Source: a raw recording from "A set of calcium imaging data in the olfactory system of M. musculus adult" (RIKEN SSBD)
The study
Two-photon calcium imaging in living adult mice, from sensory neurons in the nose to mitral/tufted cells in the olfactory bulb, comparing activity during nasal airflow and during odors at several dilutions.

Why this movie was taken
It is one trial of a concentration series with guaiacol and acetophenone, here guaiacol 1:2700 (read from the file label). The mouse is tracheotomized, with artificial sniffing at one cycle per 0.6 s (inferred). GCaMP3, brighter when calcium rises, is in mitral/tufted cells; the signal is thought to come from their dendrites in glomeruli (inferred). Both panels show the same 509 x 24 µm strip. Top: gray fluorescence, fixed contrast, lightly smoothed. Bottom: dF/F against the mean of 48-53 s; black no change, red +30%, yellow +80%, white +150% or more, blue -25%, cyan -50%. The 207 frames, 0.106 s apart, each average 3 scans and cover 48.0-69.8 s of a 73 s recording. Stimulus times are not recorded; onset near 55 s is inferred from other trials of the series, offset is unknown. No motion or bleaching correction; 4 µm blur in the dF/F panel; detector offset not subtracted. The trial was not chosen for its content and may be uneventful.

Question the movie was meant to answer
Does calcium in the strip change around the presumed odor time, and if so where, when and in which direction?

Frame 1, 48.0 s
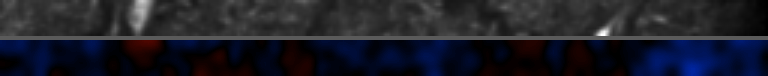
Mitral and tufted cells, the output neurons of the olfactory bulb, are being filmed through GCaMP3, probably mostly in the dendritic tufts they send into glomeruli. Each glomerulus collects axons from sensory neurons carrying one receptor type. Those axons release glutamate onto the tufts, and depolarization then admits calcium, while periglomerular, short-axon and granule cells inhibit the output. A response can therefore go either way: calcium rises where excitation wins, and may fall below its resting level where inhibition silences ongoing firing. Because the mouse is tracheotomized, sniffing is imposed separately from breathing, and in other work airflow alone can drive some sensory neurons. Guaiacol at 1:2700 will test which parts of this strip respond beyond that airflow-driven background.

For now the system is in its pre-odor state. The neuropil is dim and finely textured, crossed by two brighter elongated profiles that are probably thick dendrites or strongly expressing cells. Calcium lies close to its baseline mean, with weak patches slightly above and below it and no glomerulus-sized domain clearly active. One frame cannot separate sniff-linked fluctuation from noise, and the broader dip near the dark end of the strip is especially doubtful, because little fluorescence there makes dF/F unreliable.

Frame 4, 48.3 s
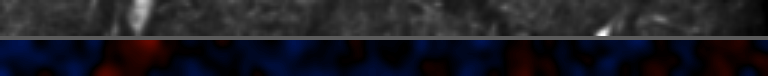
The mitral/tufted network is still at its pre-odor baseline, with no sustained response. The neuropil beside the thick left-hand profile rises weakly together by about 5% at 48.1 s, is still partly raised at 48.2 s, and is back slightly below baseline by 48.3 s. A burst of airflow-driven sensory input could depolarize neighbouring tufts in this way. However, the interval covers only about half an imposed sniff, so no rhythm can be read yet. A fall of a few percent in 0.2 s is not too fast for GCaMP3, which in other work decays over roughly 0.2-0.25 s in beating heart cells (PMC4630588). Calcium decline, slight tissue movement through the focal plane and noise all remain possible.

The thick profile itself stays slightly above its mean, but a small shift of such a bright edge could produce that without any calcium entry. The dip near the dark end has gone within a frame or two, which argues against sustained inhibition there.

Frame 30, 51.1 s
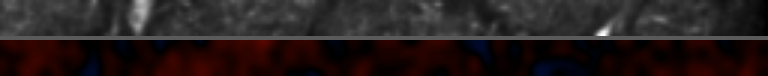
The mitral/tufted network is still in its pre-odor state, but its neuropil is already paced by the imposed sniff. GCaMP3 fluorescence is modestly above baseline across most of the strip at 48.7 and 49.3 s, falls below it nearly everywhere by 49.7 s, recovers through 50.1 s and is weakly raised again at 51.1 s. These swings reverse every 0.6 s for several cycles, so they are not the start of a response.

Rhythmic airflow, possibly through mechanosensitive sensory neurons, probably depolarizes several glomeruli together: in other work, patterned airflow excites sensory axons in about half of all glomeruli (PMC13116878). The swing is unequal here. It is strongest, about 6% either side of baseline, in the neuropil beyond the thick left-hand profile, weaker in the middle tissue, and almost absent in the tissue just left of the oblique process. Such patchiness argues against a uniform change in illumination and suits glomeruli that differ in airflow sensitivity. Pulsation through the focal plane is not excluded, because fine texture sharpens on upswings, but sideways displacement is below about 0.1 µm. Any odor response must outlast or exceed this shared background.

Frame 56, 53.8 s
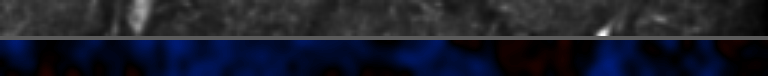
The mitral/tufted network remains in its pre-odor state, and its shared fluctuation keeps the pace of the imposed sniff. Neuropil signal falls across most of the strip at 51.5 and 52.0 s, is weakly raised over much of it at 52.4 and 52.9 s, and is low again at 53.8 s. Folded at 0.6 s, these and the earlier highs and lows fall at consistent phases.

Airflow-driven sensory input could depolarize many tufts together in this way, and swings of only about 6% do not need faster clearance than GCaMP3 can report. Sniff-linked movement through focus could contribute, because fine processes lose sharpness when the neuropil dips. Tufts just left of the oblique process scarcely join in, staying within about 1% of baseline through both highs and lows, so their sensory input is probably little driven by airflow.

A band in the middle neuropil averages about 3-5% below baseline from about 52.8 s. It has begun to sag before the presumed odor, so neither this nor the dip at 53.8 s is inhibition by guaiacol.

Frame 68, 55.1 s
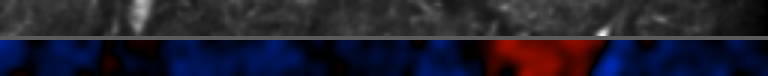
The tufts of one glomerulus-sized territory have probably begun to respond to guaiacol. Between 54.9 and 55.1 s, the neuropil just left of the oblique process goes from slightly below baseline to clearly above it, by roughly 10-20%, across about 75 µm. Its fine processes brighten too, while most of the strip dips. Receptor-matched axons releasing glutamate onto mitral/tufted dendrites that share one glomerulus would produce such a rise, with calcium entering through NMDA receptors and voltage-gated channels. The abrupt border at the oblique process fits a glomerular edge.

The surrounding dip is not evidence of lateral inhibition: similar troughs occur at 53.8 and 54.5 s, one sniff apart, before the presumed odor. In those troughs this territory stayed within about 1% of baseline, so sniff-linked focus movement is a poor explanation for its present rise. With only one frame showing it, the response still has to persist through the next sniff phase.

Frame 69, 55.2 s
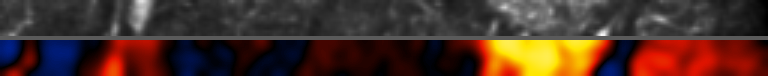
Guaiacol is now very probably driving strong, synchronous excitation in the first glomerular territory, and a second has joined it. In about 0.1 s the tufts left of the oblique process climb from roughly 20% to around 80% above baseline, and their fine processes brighten in place. That size and spatial confinement make focus movement an unlikely main cause. A volley from receptor-matched sensory axons, arriving as one sniff delivers odor, would depolarize many tufts together and admit calcium this fast.

Beyond the oblique process, neuropil that was slightly below baseline rises by about 30-40%. Its tufts probably belong to another glomerulus with weaker or slightly later input. The narrow band along the process stays near or just below baseline, as expected of a gap between glomeruli. The smaller rise beside the thick left-hand profile is less certain, since a bright edge can shift. The middle neuropil barely rises, perhaps just the shared sniff upswing, and the scattered dips remain within pre-odor range.

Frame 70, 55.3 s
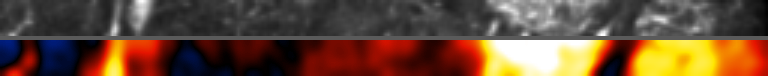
Guaiacol-evoked excitation is still building in both glomerular territories. Tufts left of the oblique process go from around 80% to about 150% or more above baseline, where the scale saturates. Those beyond it climb from 30-40% to roughly 80%, and their fine processes now stand out in place. The second territory therefore trails the first by about one frame, which could reflect a later sensory volley or simply weaker, lower-affinity receptor input. Continued glutamate release probably keeps admitting calcium, although GCaMP3's slow binding also prolongs the apparent rise.

The band along the oblique process remains near baseline, strengthening its reading as a gap between glomeruli. A thin process beside the thick left-hand profile also brightens, locally to about 80%. This makes real calcium entry more likely there than an edge shift alone, though movement is not excluded. The middle neuropil gains only about 20%, so weak odor drive, the sniff upswing or out-of-focus light could explain it. No convincing inhibition appears.

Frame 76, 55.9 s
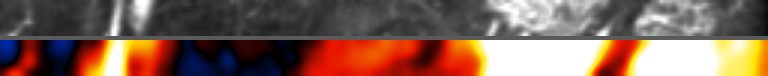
Guaiacol-evoked excitation has now outlasted a full sniff cycle, and a second sniff is probably adding to it. The territory left of the oblique process saturates the scale by 55.4 s and stays there. Beyond the process, tufts level off near 85-105% from 55.4 to 55.6 s, then step to about 150% by 55.8 s, roughly 0.6 s after their first rise. A fresh receptor volley per sniff, summing on GCaMP3's slow decay, would produce this staircase.

The middle neuropil climbs from about 15% to 30-35%, which exceeds its sniff upswing and suggests a weaker responding territory, though out-of-focus light remains possible. The seam along the oblique process also reaches almost 20%, perhaps by light spreading from its bright neighbours. The thin process beside the thick left-hand profile brightens to about 140%, probably calcium entry into an active dendrite.

Neuropil just beyond the thick profile does not follow. Its upswings reach only about 2% at 55.4 s and no more than baseline at 55.9 s, against 4-8% in most pre-odor sniffs, while its dips stay within pre-odor depth. Losing the peaks first is what early odor-evoked inhibition of airflow-driven tufts would look like.

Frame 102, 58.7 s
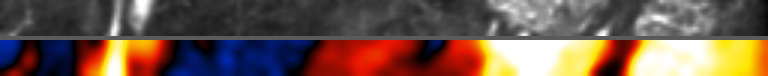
Guaiacol-driven excitation has settled into a sustained, sniff-renewed plateau, with the first sign of relaxation. Both main glomerular territories stay near or above about 130-150% for almost 3 s. GCaMP3 should have dimmed well within that time if sensory input had stopped, so odor is probably still driving the tufts. Beyond the oblique process, the signal eases at 56.9 s, is saturated again at 57.7 and 58.3 s, and eases at 58.7 s; these moments fit the sniff phase, as if each sniff renews the input. Left of the process, saturation of the dF/F display hides a decline: fluorescence above rest is about a fifth lower at 58.7 s than at 56.9 s, the same phase, while the other territory is unchanged. Receptor adaptation, reduced transmitter release or feedback inhibition could cause that. The middle territory also weakens.

Neuropil between it and the thick left-hand profile now stays slightly below baseline in nearly every frame. Its sniff swing has shrunk to about 2% either side, a third of the pre-odor size, and both peaks and troughs sink. Probably periglomerular, short-axon or granule cells are suppressing its airflow-driven tufts; bleaching or a steady focus shift would lower the level without flattening the rhythm so strongly.

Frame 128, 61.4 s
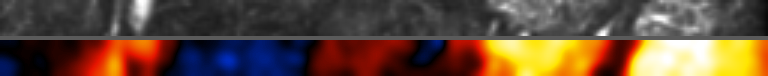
Guaiacol-driven excitation is now declining, at different rates in different places. Left of the oblique process the peaks shrink from sniff to sniff and fall steeply after about 60.8 s; beyond it each sniff still restores about 150%. At matching sniff phases (59.6 and 61.4 s), tufts left of the process drop from saturation to roughly 80-90%, the thin process near the thick left-hand profile from about 125% to 50-55%, and the middle territory roughly halves. Tufts beyond the oblique process stay near 140%.

The sniff at about 61.2-61.4 s still lifts the second territory, from roughly 117% to 147%, but barely lifts the first. Odor was therefore probably still arriving near 61 s, perhaps already thinning, so that the less sensitive input failed first. Adaptation or feedback inhibition could also explain the unequal decline. The second territory peaked last and fades last, which weakens my lower-affinity reading.

The dip between the middle territory and the thick profile swings between about -5% and -10% with each sniff, without reaching its pre-odor peaks. Persisting while excitation falls in other tufts, it fits ongoing inhibition for as long as some odor arrives.

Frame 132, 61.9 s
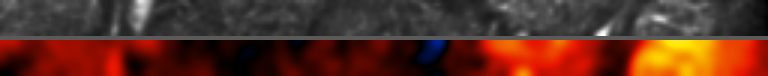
Guaiacol drive has very probably ended: at the sniff phase that started the response and later renewed it, the two main territories keep dimming. Between 61.4 and 61.9 s, tufts left of the oblique process fall from about 80% to roughly 35-45%, and those beyond it from about 140% to 65-70%. Halving within 0.5 s fits calcium clearance filtered through GCaMP3's slow unbinding, with little fresh input. The thin process beside the thick left-hand profile fades too.

Meanwhile the neuropil that had been held low moves the other way. From 61.7 to 61.9 s the long-standing dip beyond the thick profile jumps from about 12% below baseline to 3% above, higher than any upswing since the first odor sniff, and the far-left tissue rises from slightly below baseline to about 13%, locally 20%. The timing matches a sniff upswing, but the size does not: for nearly 6 s each upswing there had ended at or below baseline. Release from odor-evoked inhibition, just as excitation collapses, is the likeliest addition. Bleaching cannot reverse in this way, and slow focal drift would not do so within 0.2 s.

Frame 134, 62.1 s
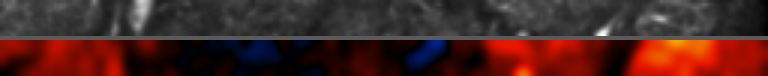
Calcium continues to clear from the guaiacol-responsive tufts, with no renewed excitation. Over about 0.2 s, the territory left of the oblique process eases from roughly 35% to 20% above baseline, and the one beyond it from about 65% to 40%. Both fade in place, and the gap between them is back near baseline, as expected if sensory axons have stopped releasing glutamate. The fall follows a time constant of roughly 0.45 s, compatible with GCaMP3 once calcium drops, so no extra cause is needed left of the process, where the sniff swing was almost absent. A small spot at the edge of the left territory stays brighter, perhaps a dendrite clearing calcium more slowly, or a bright edge that has shifted.

The neuropil beyond the thick left-hand profile slips from about 5% above baseline to slightly below it. That is the sniff downswing, but the level is roughly 8 points higher than at the same phase one sniff earlier, so release from inhibition persists beneath the rhythm. The far-left tissue stays about 15% up, roughly twice its pre-odor peaks, and must still survive the coming trough.

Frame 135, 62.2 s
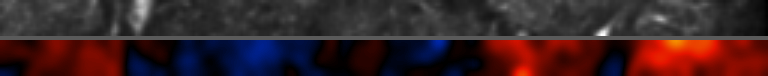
The mitral/tufted network has entered another sniff-linked trough, superimposed on the fading guaiacol response. In one frame, tufts left of the oblique process ease to roughly 15% above baseline and those beyond it to about 25-30%, while the neuropil beyond the thick left-hand profile sinks about 6% below. The two territories each lose between a quarter and a third of what remained, which is mostly what calcium clearance through GCaMP3 predicts; the shared downswing adds little left of the oblique process, where the sniff swing was tiny before the odor, and somewhat more beyond it. The trough lies fourteen 0.6 s cycles after the pre-odor one at 53.8 s, so the broad dip, including the gap along the oblique process, is no evidence of new inhibition. Beyond the thick profile it is only as deep as before the odor, and shallower than the troughs of the last few odor sniffs, so inhibition there has largely lifted.

Both glomerular territories staying raised through the trough shows that residual calcium, or GCaMP3 still unbinding it, outlasts the drive. The far-left tissue falls by about half, to roughly 7% above baseline, so its late rise is sniff-modulated but not erased.

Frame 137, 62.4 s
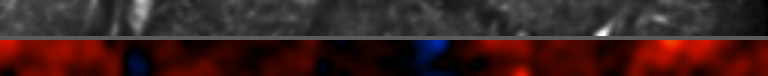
The mitral/tufted network has left its trough on the next sniff-linked upswing, but guaiacol excitation does not return with it. Most of the recovery comes in about 0.1 s: the neuropil beyond the thick left-hand profile is still about 4% below baseline at 62.3 s, then rises to about 5% above it by 62.4 s. The gap along the oblique process also returns to baseline, confirming that the trough was transient rather than new inhibition.

This is the sniff phase at which the response first surged, twelve cycles earlier. Yet tufts left of the oblique process hold near 10%, and those beyond it ease from about 25% to 15-20%. In the second territory, which carried the sniff rhythm before the odor, residual calcium clearance probably outweighs the upswing, supporting odor offset.

The far-left tissue climbs back to about 13%, locally near 20%, so any late rise there is still strongly sniff-modulated. One small patch of the middle neuropil, on the side toward the left glomerular territory, stays about 5% below baseline; local inhibition, loss of tonic drive or displaced texture could explain it.

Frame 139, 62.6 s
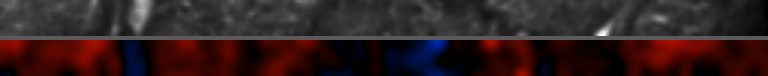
Calcium clearance has brought most of the guaiacol-responsive tufts close to rest, with no sign of renewed drive. Tufts left of the oblique process fall from about 10% to near baseline, keeping only small raised spots. Those beyond it ease from about 17% to 9%, still the slower territory to recover, and their fine processes dim in place.

The neuropil just beyond the thick left-hand profile instead rises to about 10%, locally near 15%, at 62.5 s, then partly subsides. The timing is a sniff upswing, but this peak exceeds every pre-odor one. Because this is the tissue that lay low and lost most of its rhythm during the odor, rebound after inhibition is a good explanation.

The low patch in the middle neuropil moves oppositely, widening to about 6-9% below baseline. A uniform brightness change cannot explain that; loss of tonic drive through sensory adaptation, lingering local inhibition or an after-hyperpolarization could. The thick profile also dips slightly, but its outline has moved by little more than 0.1 µm, so displacement is a weak explanation. Reduced activity here still needs persistence through further sniffs.

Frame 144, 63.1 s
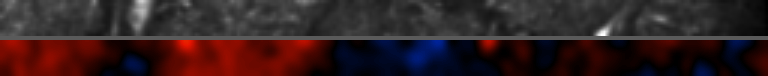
The mitral/tufted network completes another sniff cycle, but its halves now behave differently. Neuropil beyond the thick left-hand profile falls to about 5% below baseline at 62.8 s, one sniff after the previous trough, and by 63.1 s is up to about 14%, above the 62.5 s peak. A repeat at the same phase shows that airflow still paces it, while peaks twice their pre-odor height mean that post-inhibitory rebound, or another rise in excitability, is added to the rhythm rather than excluded by it.

The patch of middle neuropil toward the left glomerular territory instead stays roughly 6-9% below baseline through trough and upswing, and spreads toward a dim seam that may be a glomerular edge. Persistence over a full cycle, with little sniff modulation left, strengthens reduced tonic drive, inhibition or after-hyperpolarization following guaiacol, although slow focal drift could also lower it.

The responsive territories show no new drive. Tufts beyond the oblique process drop from about 9% to near baseline despite the upswing elsewhere, so their calcium has largely cleared. Left of the process, only a small raised spot clearly remains, perhaps a slowly clearing dendrite or shifted edge.

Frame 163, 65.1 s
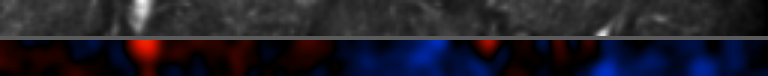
The responsive tufts have finished clearing their guaiacol-evoked calcium, and those beyond the oblique process now settle slightly below rest. Signal there is about 5% below baseline by 64.1-65.1 s, and its sniff swing has fallen to about a third of the pre-odor size. The patch of middle neuropil stays about 7-11% below baseline with a similarly flattened rhythm. A lower level together with a weaker sniff swing suggests that tonic airflow-driven input has dropped, probably through adaptation of sensory neurons after strong odor (seen in other work after longer exposures, PMC4585128), lingering inhibition or an after-hyperpolarization. Focal drift remains possible but does not by itself explain the lost rhythm.

The neuropil beyond the thick left-hand profile does the reverse. It swings from about 1-2% up to 13-16% at 63.8, 64.3 and 64.9 s, larger than before the odor and now hardly dipping below baseline, which supports lasting rebound or disinhibition.

From about 64.3 s the thick profile brightens along its ridge, by roughly 15-20%, and more locally, while its outer flank stays near baseline. The ridge brightens without moving sideways, so calcium in that dendrite or a small change of its depth is likelier than a lateral shift.

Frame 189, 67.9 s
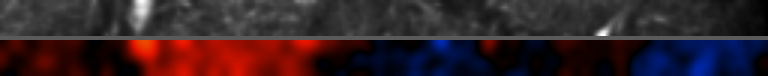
The mitral/tufted network is back in its resting, sniff-paced state, with no second odor response. The neuropil beyond the thick left-hand profile still carries the rhythm most strongly. It rises about 15-20% at 65.6, 66.1 and 67.9 s and is near baseline at 67.0 and 67.6 s, consistent with 0.6 s cycles. The swing spans roughly 100 µm and fades sharply toward the middle tissue. Such confinement suits a glomerulus whose sensory axons respond to airflow. Its fine processes also sharpen on upswings, as active dendrites or movement through focus could make them do, but the same tissue lost most of its swing during the odor, which mechanical pulsation alone would not explain.

The former guaiacol territories barely join in. Tufts left of the oblique process hover near baseline, while those beyond it sink to about 5-10% below. The low middle patch persists too, easing only with the sniff at 67.9 s. Five seconds of depression is long for an after-hyperpolarization, which makes adapted sensory input or lingering inhibition likelier, with slow drift a rival. The thick profile's ridge stays about 20-25% raised without sideways movement.

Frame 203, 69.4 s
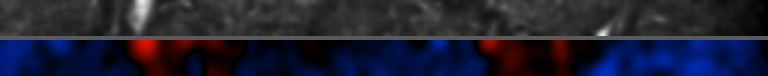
The mitral/tufted network stays at rest, and only its imposed sniff rhythm is visible. Neuropil beyond the thick left-hand profile peaks near 15-20% above baseline at 67.9 and 68.5 s, returns almost to baseline at 68.8 s, recovers to about 13-16% at 69.1-69.2 s, and is at baseline at 69.4 s. These highs and lows keep the phase of the pre-odor and post-odor cycles, so airflow, not guaiacol, is pacing them, probably through sensory input with some tissue movement possible.

The former guaiacol territory left of the oblique process stays at or slightly above baseline through both troughs. That argues against a uniform brightness change and matches its near-absence of sniff modulation before the odor. Tufts beyond the process remain about 8-12% below baseline. The low middle patch returns from about 5% to 7-9% below, so its easing at 67.9 s was only the sniff. These offsets are steady over many cycles and come with weakened sniff swings, which suits reduced sensory drive or lingering inhibition; slow drift is not excluded.

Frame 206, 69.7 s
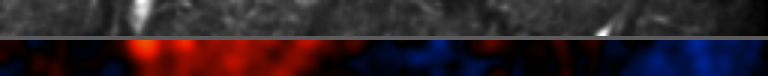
The mitral/tufted network rises on another sniff-linked upswing, again concentrated in neuropil beyond the thick left-hand profile. This tissue is at baseline at 69.5 s, rises across roughly 100 µm by 69.6 s and reaches about 15%, locally 20%, by 69.7 s, three 0.6 s cycles after the 67.9 s peak. A local burst of airflow-driven sensory input could admit calcium this fast. Its fine processes sharpen again, so some movement through focus is not excluded.

The far-left tissue recovers from a slight dip to about baseline, so the upswing is shared but unequal. The former guaiacol territories show no renewed drive: tufts left of the oblique process stay near baseline, and those beyond it remain mostly about 10% below, as reduced sensory drive, lingering inhibition or slow drift would leave them.

Over the trial, then, the clearest odor-timed change is excitation of those two territories, from about 55 s to 62 s. Neuropil beyond the thick profile shows a weaker, opposite change over the same period: it stayed low with a flattened sniff swing, then rebounded as excitation ended. That is probably odor-evoked inhibition, though its synaptic source is not shown.

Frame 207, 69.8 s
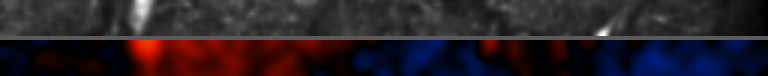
The mitral/tufted network has just passed the peak of its last sniff cycle. Neuropil beyond the thick left-hand profile eases in about 0.1 s from roughly 15% to 10% above baseline, fading most toward the middle tissue, while the far-left tissue stays at baseline or just below. GCaMP3 dimmed with a time constant near 0.45 s when the odor response ended, so a fall of this size is only slightly quicker than the end of an airflow-driven burst would give; movement through focus may add to it but is not required.

The thick profile's ridge stays raised by more than 20% as its neighbour dims, so it is not simply following the sniff; sustained calcium or a small change in its depth could hold it there. The low middle patch and the tufts beyond the oblique process remain about 6-8% below baseline, and the former left territory stays near baseline with small raised spots. Nothing here suggests renewed guaiacol drive. One frame cannot tell adapted sensory input or lingering inhibition from slow drift.

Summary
Sensory axons carrying one receptor type converge on a glomerulus and excite mitral/tufted dendrites, so GCaMP3 brightens as calcium enters, while local interneurons can oppose this. From 48.0 to 54.9 s the strip showed only weak fluctuations locked to the 0.6 s imposed sniff. Between 54.9 and 55.2 s, tufts left of the oblique process rose to about 75-80%, and those beyond it began rising about one frame later. Both are probably separate glomeruli, with a seam between them that rose by only about 10-20%. They reached about 150% or more by 55.4 and 55.8 s, the second after a step one sniff later. The left territory then declined gradually, partly hidden by display saturation, while sniffs renewed the other until about 61.3 s. The middle neuropil and a thin process near the thick left-hand profile responded more weakly or locally. Excitation then fell with a time constant near 0.45 s and had largely cleared by 62.6-63.1 s, probably after odor ended near 61 s. Meanwhile neuropil beyond the thick profile stayed low, with its sniff swing cut to about a third, until 61.7 s, then rebounded with swings larger than before. Sniff-paced fluctuation continued to 69.8 s without renewed excitation.

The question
Calcium signal clearly changes around the presumed odor time, mainly upward. The strongest rises occupy two territories flanking the oblique process: absent at 48.0 s, evident at 55.1-55.2 s, sustained to about 61 s, fading at 61.9 s and nearly gone by 63.1 s. Their size, confinement and persistence exceed the sniff background. A smaller downward change, averaging about 5-7%, occupies the neuropil between the middle territory and the thick profile from about 55.5 to 61.7 s. It ends within 0.2 s as excitation collapses, and it recurs in four other odor trials of the same strip, so odor-evoked inhibition is likely and bleaching or random drift is not. Guaiacol as the cause and odor offset near 61 s remain inferred, because stimulus times and a clean-air trial are missing. The acetophenone trials do excite this strip at the same time in a different pattern, which supports an odor-specific response.

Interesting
1. The two territories keep different time courses: the one beyond the oblique process starts about 0.1 s later and fades later. Receptor affinity, odor clearance or local inhibition could differ. The fading difference is fairly certain, the onset lag less so; in the guaiacol 1:100 trial both start in the same frame, as expected if concentration sets the lag. Repeats, with sensory-axon calcium imaged alongside, would test this.

2. The sniff rhythm is strongest in about 100 µm of neuropil beyond the thick profile, and it depends on odor: about 6% either side of baseline before, 2% during, 8% after. Its tufts probably receive airflow-sensitive input that odor-driven interneurons suppress. Lateral sniff-locked displacement is below about 0.1 µm and mechanical pulsation should not shrink with odor, so a neural origin is likely, although depth movement was not recorded. Stopping airflow, with a calcium-insensitive reference fluorophore, would test it.

3. The middle patch and tufts beyond the oblique process stay about 5-10% low after the odor, with sniff swings cut to roughly a third. The patch began sagging before the odor, but its post-odor low recurs in the other trials and recovers by the next baseline, so random drift is a poor explanation. Adapted sensory neurons would lower both level and rhythm; lingering inhibition is the alternative. Sensory-axon imaging and local GABA receptor block would separate them.

